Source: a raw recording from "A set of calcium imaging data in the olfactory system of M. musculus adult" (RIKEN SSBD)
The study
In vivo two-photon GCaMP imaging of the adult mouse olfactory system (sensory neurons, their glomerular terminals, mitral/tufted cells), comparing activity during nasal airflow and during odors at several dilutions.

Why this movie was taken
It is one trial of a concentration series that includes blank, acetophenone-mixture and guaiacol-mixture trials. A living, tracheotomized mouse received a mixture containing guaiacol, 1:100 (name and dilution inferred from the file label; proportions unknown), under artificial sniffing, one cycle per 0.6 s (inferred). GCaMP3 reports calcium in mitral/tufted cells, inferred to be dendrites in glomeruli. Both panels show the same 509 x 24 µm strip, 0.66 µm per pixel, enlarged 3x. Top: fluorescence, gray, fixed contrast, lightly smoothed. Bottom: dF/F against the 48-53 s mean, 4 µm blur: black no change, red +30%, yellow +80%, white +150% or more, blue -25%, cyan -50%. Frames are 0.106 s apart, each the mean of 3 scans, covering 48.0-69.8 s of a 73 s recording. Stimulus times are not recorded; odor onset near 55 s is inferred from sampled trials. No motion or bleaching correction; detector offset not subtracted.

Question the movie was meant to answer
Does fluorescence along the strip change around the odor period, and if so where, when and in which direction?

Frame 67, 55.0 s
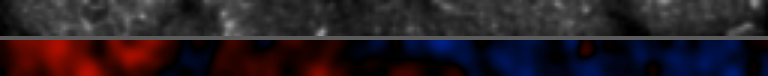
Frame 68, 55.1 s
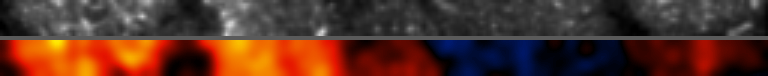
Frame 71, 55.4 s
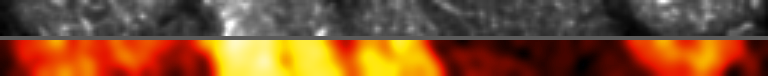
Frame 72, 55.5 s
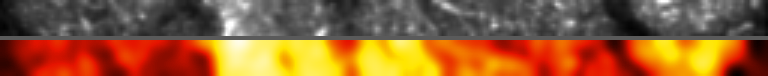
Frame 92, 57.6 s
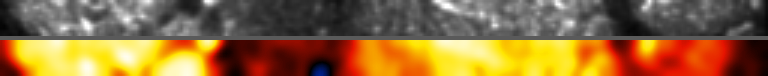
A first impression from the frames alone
The order of switching on predicts the order of switching off. Seen: the cluster unit lights first (55.1 s), the third unit about 0.1-0.3 s later, the late-recruited tissue last (55.5 s). The cluster then collapses first (56.6-58.0 s), the third unit next (about 58.1-59.0 s), while the late-recruited tissue only declines and keeps pulsing. Inference: one sensitivity ranking could set both, with the most sensitive receptors recruited earliest and pushed earliest into block. The order is also spatial, so a spreading inhibitory or ionic process is an alternative. The far-end patch is a partial exception: it switches on with the third unit but only weakens during odor. Three units in one trial cannot establish a rule.

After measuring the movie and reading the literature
Smell units that lit first also faded most
In one strip of a mouse's smell-processing center, six units exposed to a strong odor faded in nearly the order they had lit up, once a switching flash also seen without odor was removed from one unit, but only two truly fell silent and the cause was not tested.

Untested first: cause was not tested, there is one mouse, one area and one trial at this dilution, and the six-unit result depends on a correction made after seeing the data.

Each glomerulus gathers input from one receptor type. The reader proposed that glomeruli switching on first switch off first, through one sensitivity ranking. For the three named units the sequence is real. With strong guaiacol mixture the cluster rises at 55.02, its neighbor at 55.11 and the late tissue at 55.45 s; they fall to half at 57.01, 57.86 and 60.40 s. Two are silenced; the third keeps pulsing. Saturation, offset and averaging do not explain the collapse gap.

The apparent exception is the left unit, which rises with the cluster but keeps 93% of its peak. It gives a flash of the same size in the blank. Subtracting that puts its odor onset last, at 55.66 s, and onset then orders 14 of 15 pairs for both half-fall and remaining level. Without that unit it is 9 of 10; with it uncorrected, 9 of 15. Over four odor trials, onset against remaining level gives 28 of 29 pairs with the unit left out, 36 of 46 as measured and 38 of 43 corrected. Pairs share units, so these counts overstate independence. Half-fall time agrees less well.

A spreading process is unlikely: collapse is simultaneous within each unit, the tissue touching the cluster's other side pulses to odor end, and distance predicts less well.

Sensitivity is plausible but not shown. The two silenced units are the two strongest in the weakest trial, and the cluster goes from sustained at 1:8100 to sag and rebound at 1:900 to silence at 1:100. Yet weak-trial response orders fewer pairs than onset (22 against 28 of 29), perhaps because that trial used another odor. I infer that effective drive by the delivered odor sets both onset and failure, probably by depolarization block; inhibition in the bulb is not excluded.

The collapse itself is known. PMC11633753 reports that the most sensitive glomerulus collapses below baseline at strong odor and rebounds, and traces this to sensory neurons. It also finds that glomerulus late, not early, at strong odor, which the cluster contradicts here. What I did not find in print is onset rank matched to depth of fading across glomeruli in one trial. The source paper was not found and may show it.

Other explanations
1) Bulbar inhibition graded by each glomerulus's own drive: about 18%. For: only mitral/tufted calcium was imaged. Against: silence lasts over 8 s beyond the odor; PMC11633753 found the same collapse in axons, unaffected by GABA-B and D2 blockers. Not excluded here.
2) Receptor adaptation or mixture antagonism without block: about 12%. For: mixtures; far falls below baseline at Acp8100. Against: pulses lost completely, then strong rebound at 1:900.
3) Spreading inhibitory or ionic process from C: about 5%. For: C, T and late are adjacent. Against: Lb touches C and pulses to 61.0 s, far is distant yet sags third; no front within units; distance orders 9/15 pairs (6/10 with L left out), against onset's 14/15 or 9/10.
4) Chance or analysis choice: about 5% for the C-T-late order, much higher for the six-unit rule, which goes from rho 0.09 to 0.94 on correcting one unit.
5) Bleaching, focus, saturation or display: under 2%; neighbors stay bright in the same frames and half-falls do not move with offset subtraction.

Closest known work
PMC11633753 (Sci Adv 2024; opened, passages). Same: two-photon mitral/tufted glomerular imaging over concentrations; the most sensitive glomerulus goes from sustained at weak odor to rapid collapse below baseline at strong odor, with delayed rebound; attributed to transmission failure in sensory neurons. Differs: analyzed for the primary glomerulus; the passages read do not relate onset rank to collapse rank across glomeruli or describe a second one failing later. It reports that the primary glomerulus lags at strong odor, unlike C. Left as new: onset rank matching depth of sag across several glomeruli within a trial, and a second glomerulus silenced after the first.
PMC9757753 (depolarization block; cited; could not be opened): lead only.
PMC5684307 (primacy code), PMC6397951 (glomerulus-specific onset latency), PMC8059884 (diverse input dynamics): abstracts only.

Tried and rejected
My first draft rejected onset as a predictor and favored sensitivity; the check against the blank reversed this, because the rejection rested on one unit with a non-odor flash. Also against the onset rule: L as measured; Acp900 falls from 10/10 to 7/10 pairs when L is corrected; onset v half-fall is only 3/6 (Acp900) and 1/3 (Acp8100) with L left out, where most half-falls merely mark odor end; T-far onset difference 0.01 s. Half-rise time, baseline brightness, peak and Gua900 onset did not predict half-fall with L uncorrected (not redone after correction). Not run: repeats of this dilution, other areas, weak guaiacol series, sensory axons. Raw data: each frame averages 3 scans (0.106 s), so the C-T onset lag is at the limit, but averaging cannot make the 0.85 s gap in collapse. The blur is in the color panel, which I did not measure; the gray panel is also lightly smoothed, which mixes unit edges, so edges were left out. The excerpt ends at 69.8 of 73 s, so later recovery is unseen. Peaks were not compared across trials because C's resting level relative to L varies (0.81 v 0.46; F0).

